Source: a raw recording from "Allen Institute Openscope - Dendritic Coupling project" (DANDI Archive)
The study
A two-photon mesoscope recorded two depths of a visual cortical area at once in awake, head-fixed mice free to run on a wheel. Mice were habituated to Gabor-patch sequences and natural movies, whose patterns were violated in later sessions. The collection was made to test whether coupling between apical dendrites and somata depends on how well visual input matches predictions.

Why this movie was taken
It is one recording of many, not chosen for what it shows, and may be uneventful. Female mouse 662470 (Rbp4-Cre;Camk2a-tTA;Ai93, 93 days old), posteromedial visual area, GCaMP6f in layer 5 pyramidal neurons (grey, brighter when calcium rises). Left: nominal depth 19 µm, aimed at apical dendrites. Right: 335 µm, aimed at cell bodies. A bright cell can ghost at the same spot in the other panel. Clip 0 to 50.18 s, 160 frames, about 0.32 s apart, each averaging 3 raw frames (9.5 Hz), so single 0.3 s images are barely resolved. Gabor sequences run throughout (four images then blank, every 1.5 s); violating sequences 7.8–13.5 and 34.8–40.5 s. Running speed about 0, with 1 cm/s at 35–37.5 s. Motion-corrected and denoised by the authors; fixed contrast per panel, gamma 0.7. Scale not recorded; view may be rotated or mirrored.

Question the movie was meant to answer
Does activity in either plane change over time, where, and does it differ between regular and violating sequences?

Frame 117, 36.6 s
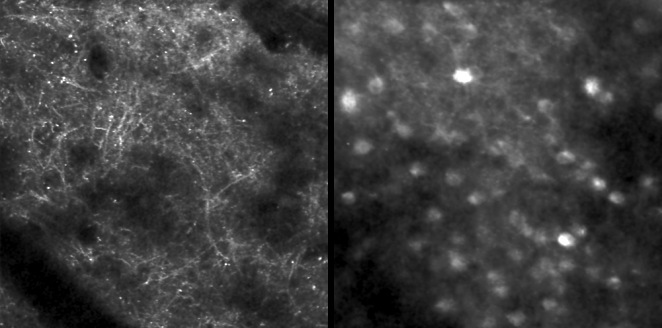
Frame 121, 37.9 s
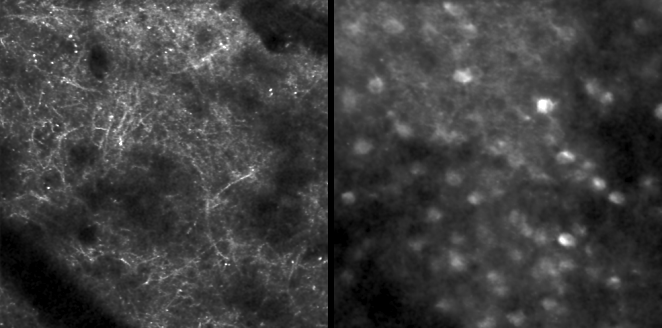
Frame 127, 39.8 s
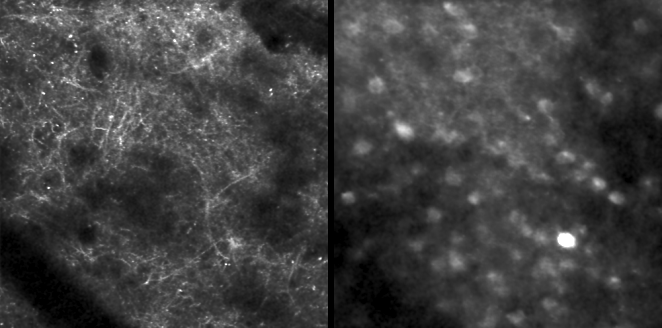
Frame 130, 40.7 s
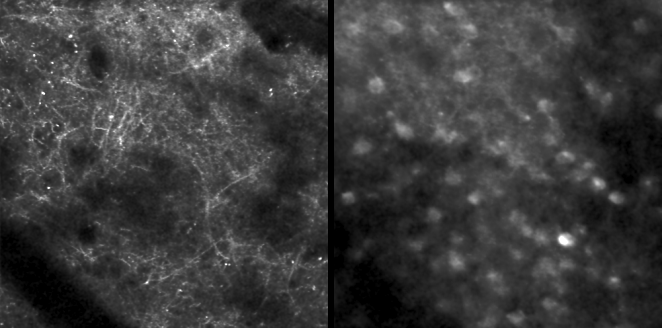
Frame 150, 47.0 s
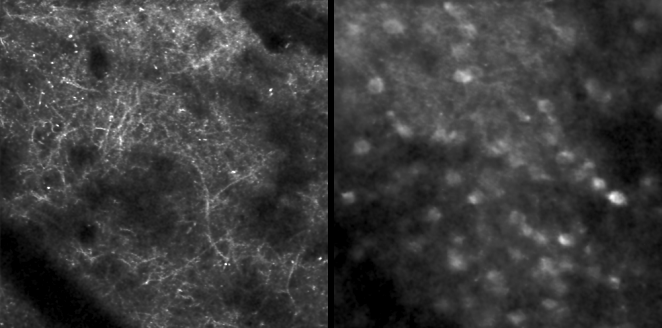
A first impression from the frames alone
Tuft segments light late in a sustained somatic burst. Seen: the left-central soma jumps at 42.3 s and stays clipped to 42.9 s. Separated tuft segments light only at 42.9 s, about two displayed frames after onset, and are dark by 43.6 s. The same soma burst more weakly at 39.8 s with no broad tuft event. Back-propagation of single spikes takes milliseconds, so a lag of about 0.6 s does not fit simple passive following. Inference: the tuft may join only after burst strength or coincident tuft input crosses a threshold. Equally, the branches may belong to another cell, including the right-hand soma that rose at the same time.

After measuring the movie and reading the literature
Dendrite flash one frame after somatic flash
Once in one movie, a set of surface dendrite segments lit about a third to half a second after a cell body below them, but nothing here shows that they belong to that cell, and a close pair like this is as common as chance would give.

In layer 5 pyramidal neurons a burst at the cell body can accompany a calcium event through the apical tuft. The first reader saw a soma brighten at 42.3 s and tuft segments only at 42.9 s, and suggested that the tuft joins late, above a threshold.

The test that matters, whether these branches belong to this soma, cannot be run: no trunk is visible and the pairing occurs once. My substitute failed too. Over 43 tuft events nearby somata often share the tuft's peak frame (10 against 3.4 by time shift), but shuffling soma positions gives the same number (9.5, p=0.50). Timing and position therefore do not identify partners in these movies.

What is seen is one real event. Eight separated segments rise together, within 0.13 frame of one another, strongest at frame 137. The left-central soma starts at 135 and peaks at 136. Its core is clipped, which stretches the delay. Unclipped or barely clipped proxies give 0.33-0.41 s at half-rise; at 20% rise they give 0.38-0.55 s, nearer the original 0.6 s. The peaks are one displayed frame apart. The somatic halo shows a brief transient, not a sustained burst.

Processing matters. Three raw frames are averaged per image, and the authors' denoiser leaves a 5-8% plateau about 30 raw frames on either side of a dendrite event (step up in 61 of 62). The weaker soma event at 39.8 s falls on the leading edge of that plateau, so whether the tuft answered it cannot be decided; a small bump there slightly favours a shared cell. Processing alone does not readily explain the delay, because the soma's crosstalk ghost, processed with the tuft, still peaks one frame earlier.

For a shared cell: the tuft centroid lies 22 px from the soma, and no other visible soma starts strongly with the tuft. Against: a soma this close peaking one or two frames earlier occurs for 1 of 43 tuft events, where chance gives 1.46. The tuft pattern probably also fired once in another session of this mouse without a visible event at the expected soma site, in a plane 20 um deeper.

I lean to two cells active close in time (about 50%), then a late tuft of the same cell (25%), then a same-cell event with exaggerated delay (20%). These are judgements. A burst threshold, resting on two somatic events, is untested. Francioni 2019 (PMC6974354) already reports tuft failures for weaker somatic events, and peak offsets up to 1 s in its supplement caption. Raw full-rate traces over the whole session would decide.

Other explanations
1. Same neuron, tuft truly late (about 25%). For: overlap in position, large somatic event, 1 strong pairing in 2 soma events, the hint at frame 128, lag of 0.38-0.55 s at 20% rise. Against: n = 1; the unclipped halo already falls while the tuft rises most; 1 of 43 close pairs is the chance rate. A threshold on burst strength is a narrower claim still, resting on two soma events.

2. Same neuron with near-simultaneous onset, lag exaggerated by clipping, 3-frame averaging, denoising over +/-30 raw frames, and somatic build-up (about 20%). For: clipping alone stretches half-rise lag from 0.33-0.41 to 0.53 s; denoiser plateau in 61 of 62 events. Against: the soma's ghost passed through the same left-plane processing and still peaks one frame before the tuft, so processing alone does not readily create the whole lag.

3. Right-hand soma is the parent (about 4%): lag 2 frames, about 175 px away, tuft dark at its frame-15 event. Soma-only events are common, so this does not exclude it.

4. Tuft event itself a ghost or motion (about 1%): the left-plane ghost is a diffuse blob at the soma position, unlike the thin segments.

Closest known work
Nearest: PMC6974354 (opened, passages; Francioni 2019, V1 layer 5). Same: somatic and tuft calcium in awake mice, tuft-wide synchronous events, about 39% of somatic events not detected in the tuft and attenuation dependent on amplitude, coupled events attributed to high-frequency bursts or strong tuft input. The Figure 1 supplement 2D caption plots intervals between coincident peaks and shows two cases offset by 1 s, so a peak offset of one displayed frame (0.32 s) is within the published range. Different: sparse labelling with reconstructed neurons, planes 170 um apart, V1 not PM. Left as new here: nothing established, only one unassigned soma-tuft pair in PM.

PMC10860604 (opened): sister project, different neurons for soma and tuft.

PMC10192216 (opened): sister data descriptor; same-neuron coupling not in the passages read.

PMC13537764 (opened): tuft and soma populations in frontal cortex; no soma-to-tuft delay within one neuron in the passages read.

PMC4358988 (not opened, abstract only): coincidence detection by bursting.

PMC8589150 (not opened, abstract only): burst-control model.

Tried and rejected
- Zero-lag excess as proof that the method detects same-cell coupling: rejected. Far somata show it as strongly (42 against 15.7) as near ones (10 against 3.4), several far lags, including +2 (33 against 16), also exceed the time-shift null, and position shuffling abolishes it.
- Weak glow at frames 127-129 as graded coupling: not usable because of the denoiser plateau.
- Other in-plane parents: sites at (86,44) and (268,100) rise weakly at frames 136 and 137 and fired more strongly at frames 29 and 125 without this tuft.
- Pair in rec_15985474: best tuft match 0.37, equal to the null maximum, so not testable.
- Tuft-template matches of 0.60-0.62 at frames 118 and 158 of rec_15985378 are probably overlapping parallel branches (inference) and weaken the specificity of the frame-103 match; there some segments were weak or absent.
- A check crashed on a movie with no qualifying tuft event; rerun as a check. rec_15984586 gave no qualifying tuft event, so the 43 come from four movies.
- The denoiser's paper was not found; DeepInterpolation is my inference from the +/-30-frame window.

